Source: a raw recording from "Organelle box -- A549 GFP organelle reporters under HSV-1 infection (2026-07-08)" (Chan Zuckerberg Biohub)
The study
Live A549 human lung adenocarcinoma cells, each well carrying one GFP-tagged organelle marker, are left uninfected or given mCherry-tagged herpes simplex virus 1 (HSV-1) at MOI 3 and filmed on a spinning-disk confocal. The collection allows organelles to be compared with and without virus.

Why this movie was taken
It is one of 32 virus-treated fields with this marker (wells B2, C2); 18 uninfected fields (A2, D2) are controls. It was not chosen for what it shows and may be uneventful. Top left: GFP-TOMM20, mitochondrial outer membrane, a maximum projection that may not span the cells' whole depth. Top right: label-free phase reconstructed from brightfield, one plane. Bottom left: the virus's mCherry, which fills infected cells, one plane. Bottom right: Hoechst (DNA), one plane. Seven frames, at 0, 3, 6, 9, 12, 15 and 18 h after virus was added; 0.351 µm per pixel. Cells can move, divide or detach unseen between frames. Fluorescence is shown with gamma 0.7 and fixed contrast, and the brightest parts can saturate; bleaching, drift and focus are uncorrected. Fields of one well may overlap and are not independent replicates.

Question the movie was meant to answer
Do the mitochondria, cell shape, nuclear DNA stain and viral mCherry signal change over 18 h after virus is added, and if so when and in which cells?

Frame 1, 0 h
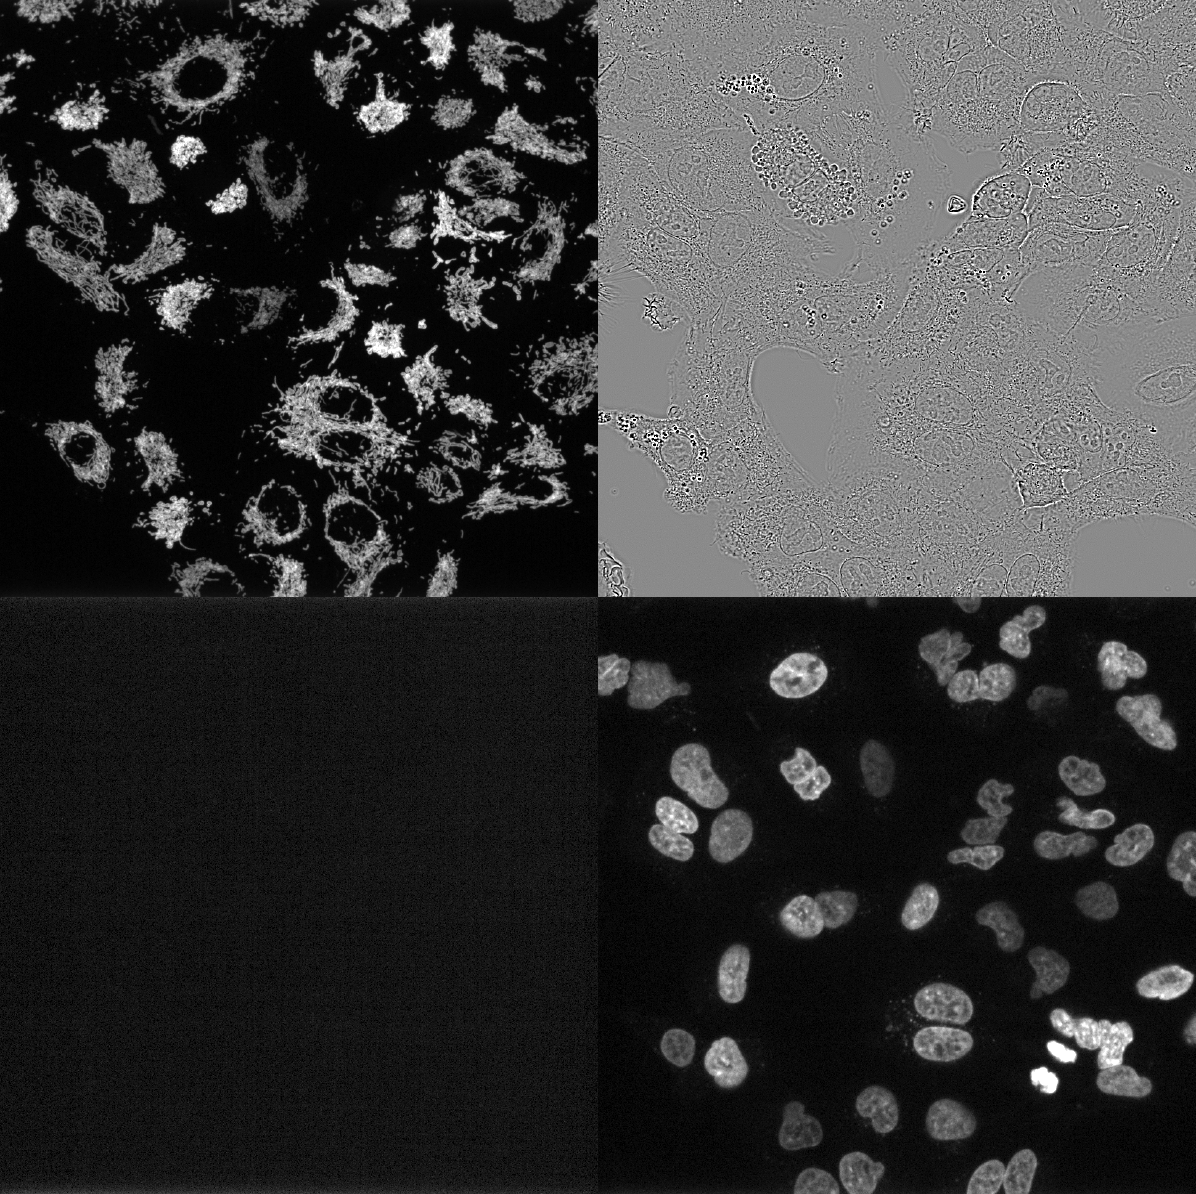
These A549 cells are lung epithelial tumour cells growing as a spread, incomplete sheet. GFP-TOMM20 marks the mitochondrial outer membrane, where TOMM20 serves as a receptor for imported proteins, and Hoechst reports the amount and packing of DNA. In other work, HSV-1 delivers its genome to the nucleus, expresses genes in a cascade, builds replication compartments that push host chromatin aside, and eventually rounds the cell. The movie asks whether mitochondria follow that course, with mCherry showing which cells express viral genes.

At 0 h no cell has mCherry above background, as expected before viral expression; this cannot show which cells have taken up virus. Mitochondria already differ between neighbours: some cells spread filaments around the nucleus, while others hold them in dense, bright clumps, probably reflecting cell thickness, shape and reporter level. Most nuclei have textured chromatin, and many are lobed or indented, so irregular nuclei here are not a sign of infection. Two compact, intensely stained DNA masses lie side by side in one crowded group, probably sister chromosome sets late in division, though dying nuclei could look similar. A few cells are packed with refractile granules, possibly lipid droplets or vacuoles. This variation is the baseline for later change.

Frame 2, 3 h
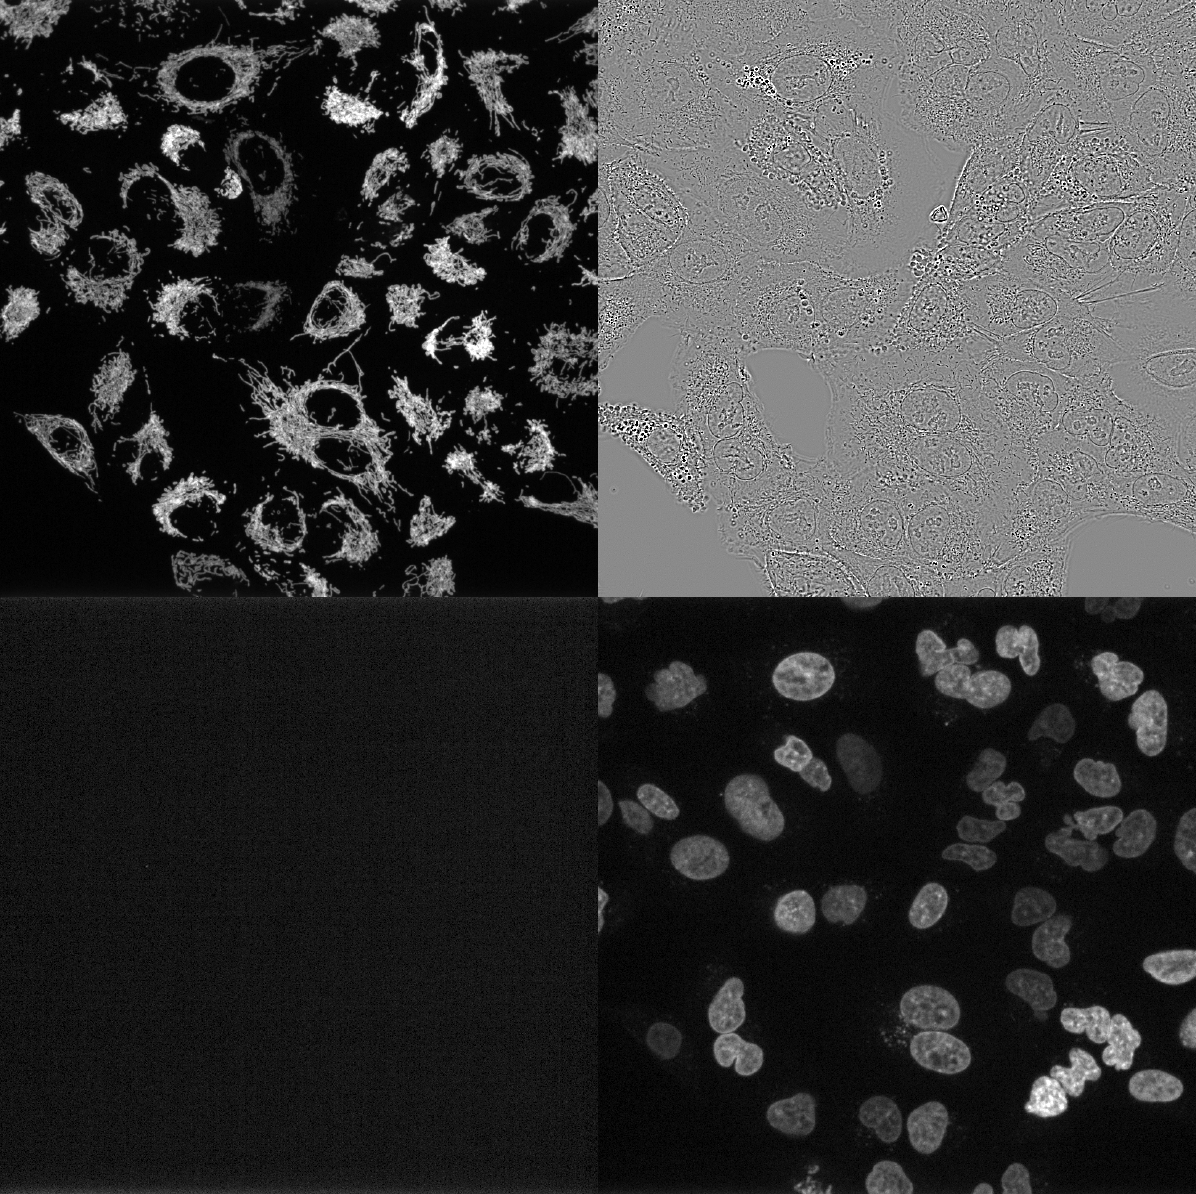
The cells are still spreading and reorganising, with no viral mCherry above background at 3 h. In other work HSV-1's earliest genes are active by this time, so the dark channel does not rule out infection: the reporter may be expressed later, still be maturing, or be too weak to see.

Mitochondria in many cells have opened from compact clumps into longer filaments and perinuclear rings. The central pair of adjoining cells sends mitochondrial strands well beyond its nuclei. Cells are also filling part of the central gap in the sheet, which narrows from about 1,100 to 630 µm², so flattening, with mitochondria carried out along microtubules, is a likely cause. Cells in uninfected fields also spread over their gaps in these three hours, with filaments and rings like these, so recovery from handling could be enough and no early response to virus is needed.

Where the two compact DNA masses lay, there are now two larger, textured nuclei, still bright. This supports sister chromosome sets decondensing after division rather than dying nuclei. Other nuclei moved or changed outline but show no consistent loss of chromatin texture.

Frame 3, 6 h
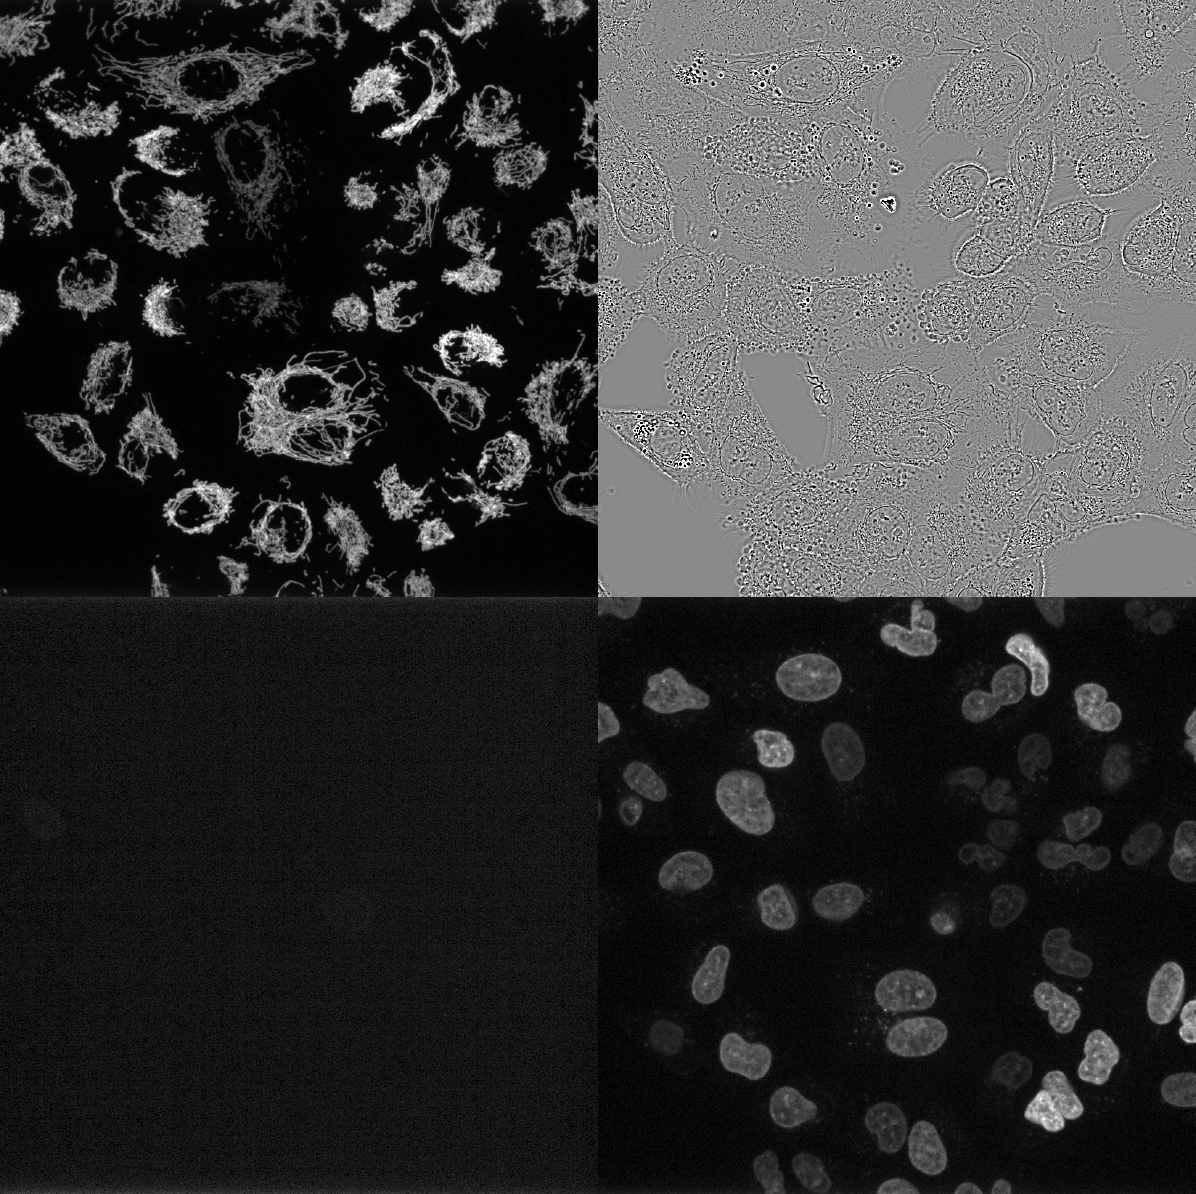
Viral gene expression is probably just becoming detectable in two cells, though their mCherry is barely above background. One, right of centre, seems to have been spread at 3 h, with a mitochondrial ring around an oval nucleus. It is now rounded, its mitochondria are a compact ball, and its nucleus looks small with a bright DNA spot. The other, near the left edge, overlies a small nucleus with a similarly bright centre. Condensed or displaced host chromatin could explain both, but rounding also lifts a nucleus out of the single Hoechst plane.

In the upper-right group, several cells have retracted into rounded bodies with sharp borders, opening gaps between them, and some nuclei look smaller and dimmer. These cells lack visible mCherry, so this may be an effect of infection before the reporter shows, or ordinary loss of adhesion.

Elsewhere mitochondria remain long: the central pair keeps its filament network, and the granule-rich cell near the top has stretched into a spindle. Mitochondrial collapse is therefore local, not general.

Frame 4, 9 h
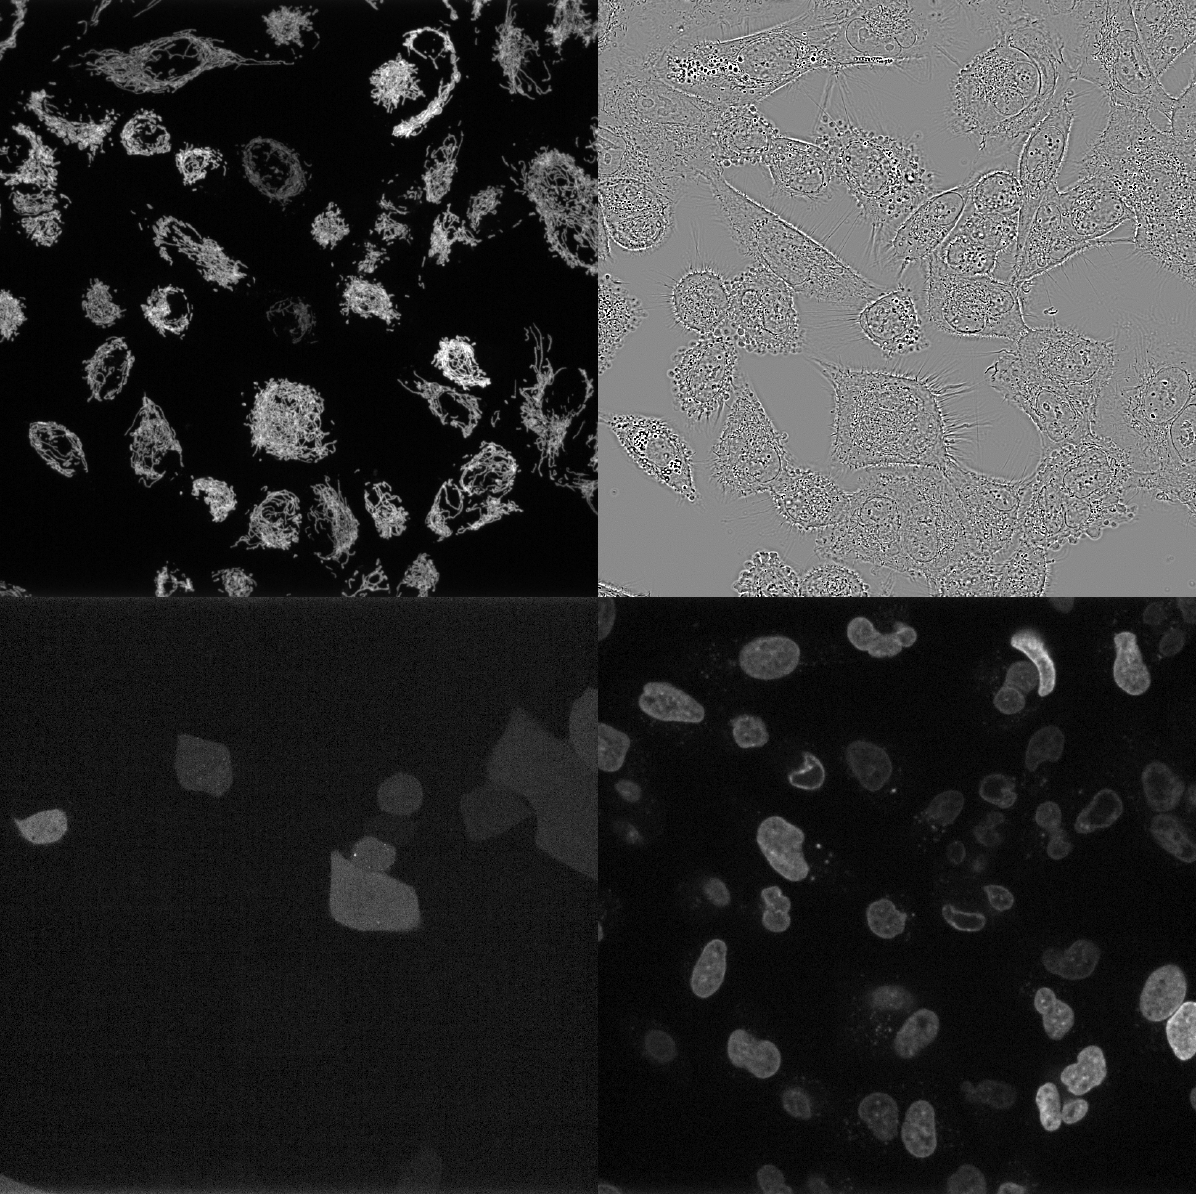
HSV-1 gene expression is now unmistakable in a subset of cells. Both faint 6 h candidates are brighter, and mCherry has also appeared in the upper-right group, a small upper-left cell and a large cell at the right edge, supporting infection there before the reporter showed.

Several mCherry-positive nuclei now have DNA concentrated at the rim around a dark interior, clearest in the upper-left cell and the angular cell right of centre. Viral replication compartments probably pushed host chromatin outward. The angular mCherry outline encloses two nuclei, perhaps through fusion of neighbours, though overlap is possible.

Retraction now affects the whole sheet: cell cover drops from about 88% to 79% of the field, whereas uninfected fields went on closing their gaps. The central pair has contracted into a square body trailing retraction fibres, its long mitochondrial strands drawn into a compact network. A square patch of mCherry there is barely above background, so its infection is probably just becoming detectable. Loss of spreading probably repacked the mitochondria, and infection may have driven the retraction. The large mCherry-positive right-edge cell keeps an extended network, so viral expression does not immediately collapse mitochondria.

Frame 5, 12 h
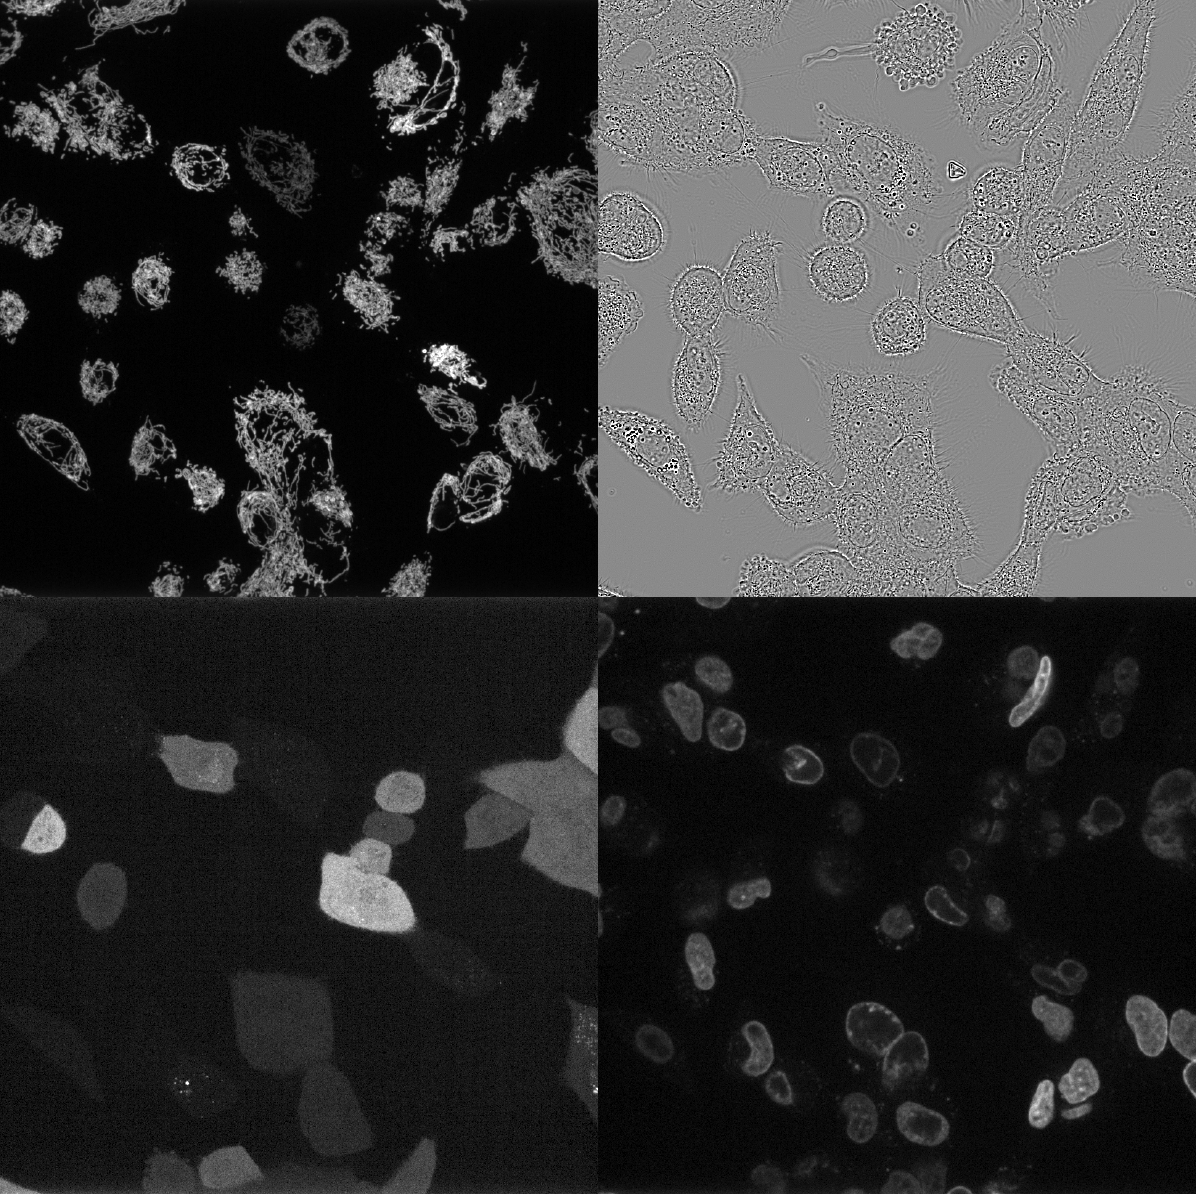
HSV-1 gene expression is now both stronger and more widespread, reaching roughly half of the cells. Cells positive at 9 h are brighter, the central pair is now clearly positive, and new weak mCherry appears in left-hand and bottom cells. These late starters could be slower primary infections or secondary spread; timing alone cannot separate them.

The central pair's two nuclei have enlarged, to about 310 to 320 µm² each in this plane from about 210 µm² for the better-focused one at 9 h, with DNA at the rim and a dim interior, consistent with replication compartments displacing chromatin. A neighbour near the top centre shows the same rim with barely detectable mCherry, so nuclear remodelling can be visible while the reporter is still weak.

The pair's mitochondria have reopened into strands although its footprint is almost unchanged, about 1,100 µm². The 9 h compaction was therefore reversible, but reopening did not need a wider cell; flattening of the body or displacement by the swollen nuclei could explain it. The right-edge cell also keeps an extended network despite rising mCherry.

The sheet has retracted further, to about 70% cover. Two abutting cells near the centre are newly round, without clear mCherry; division, stress or undetected infection could explain them. Another near the top is covered in blebs, also without clear mCherry, but keeps a compacted lobed nucleus, so division is unlikely there.

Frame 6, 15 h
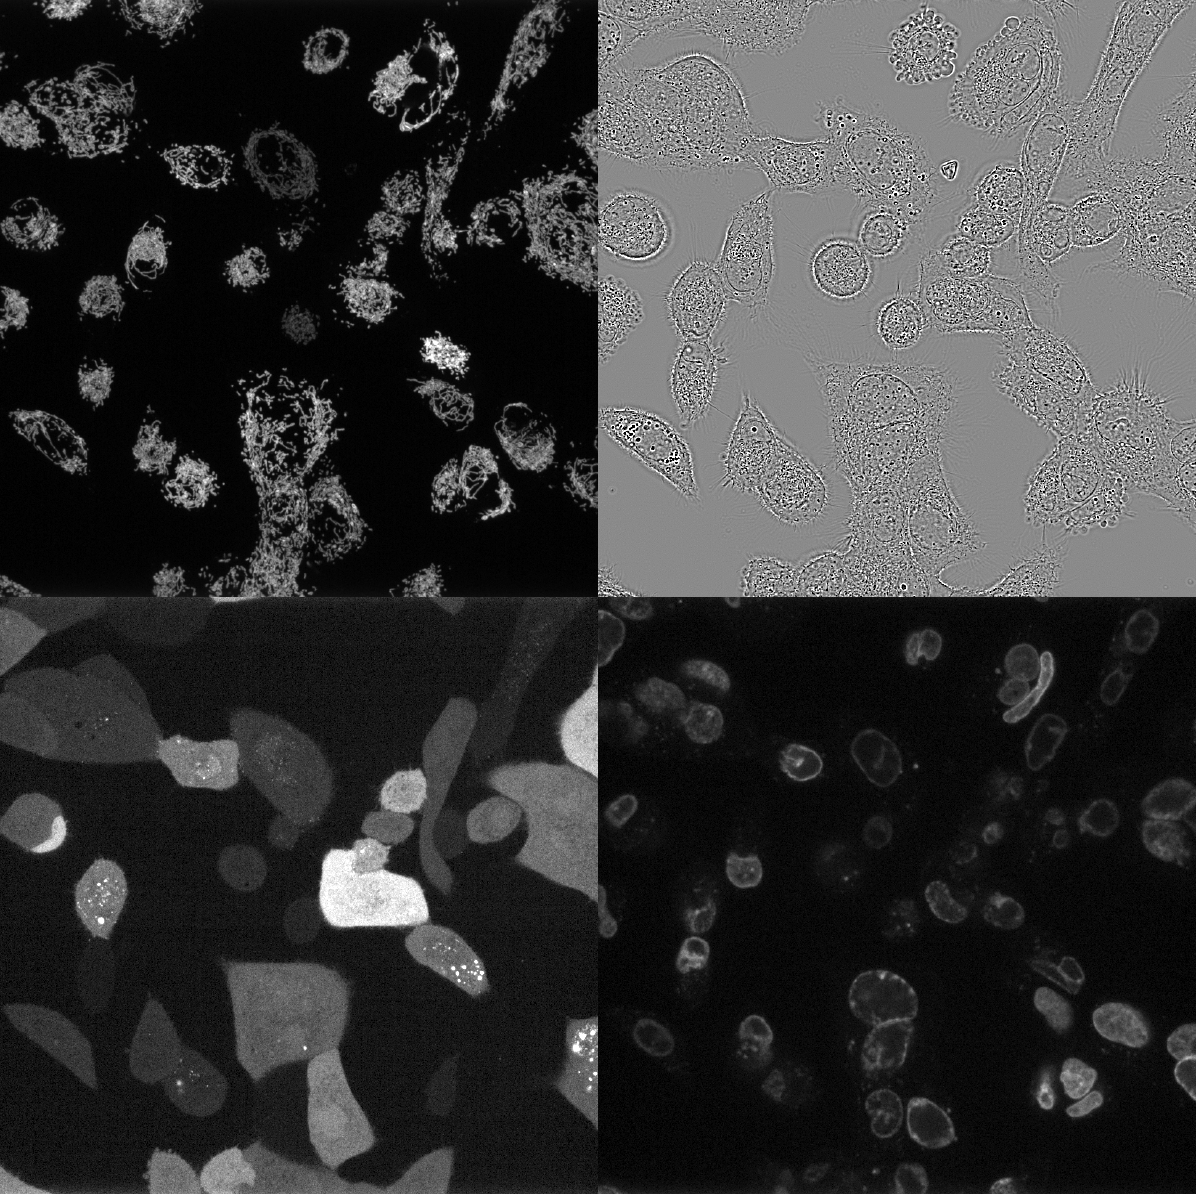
HSV-1 gene expression has now spread to most cells, about 46 of 53 nuclei in view, and the late starters are catching up. The top-centre neighbour that had rim-bound DNA with barely detectable mCherry at 12 h is now clearly positive, supporting nuclear remodelling before strong reporter signal. The abutting round cells are still round and now weakly mCherry-positive, which favours infection over division. The blebbed cell remains without clear signal, so its cause is unresolved.

Bright mCherry puncta have appeared or enlarged in several cells, including the oval left-hand cell and the one beside the brightest angular cell, and finer ones dot the weakly positive upper-right spindle cell. They could be lysosomes or autophagosomes, where mCherry survives acid, or protein aggregates; this marker cannot tell.

The central pair is now respreading, from about 1,100 to 1,400 µm², as mCherry rises, yet its mitochondria look shorter and more scattered. Loss of spreading, a likely cause of the 9 h compaction, cannot explain this, so late infection probably contributes. Many lower-right cells remain mCherry-negative with textured chromatin, showing that progression is still uneven.

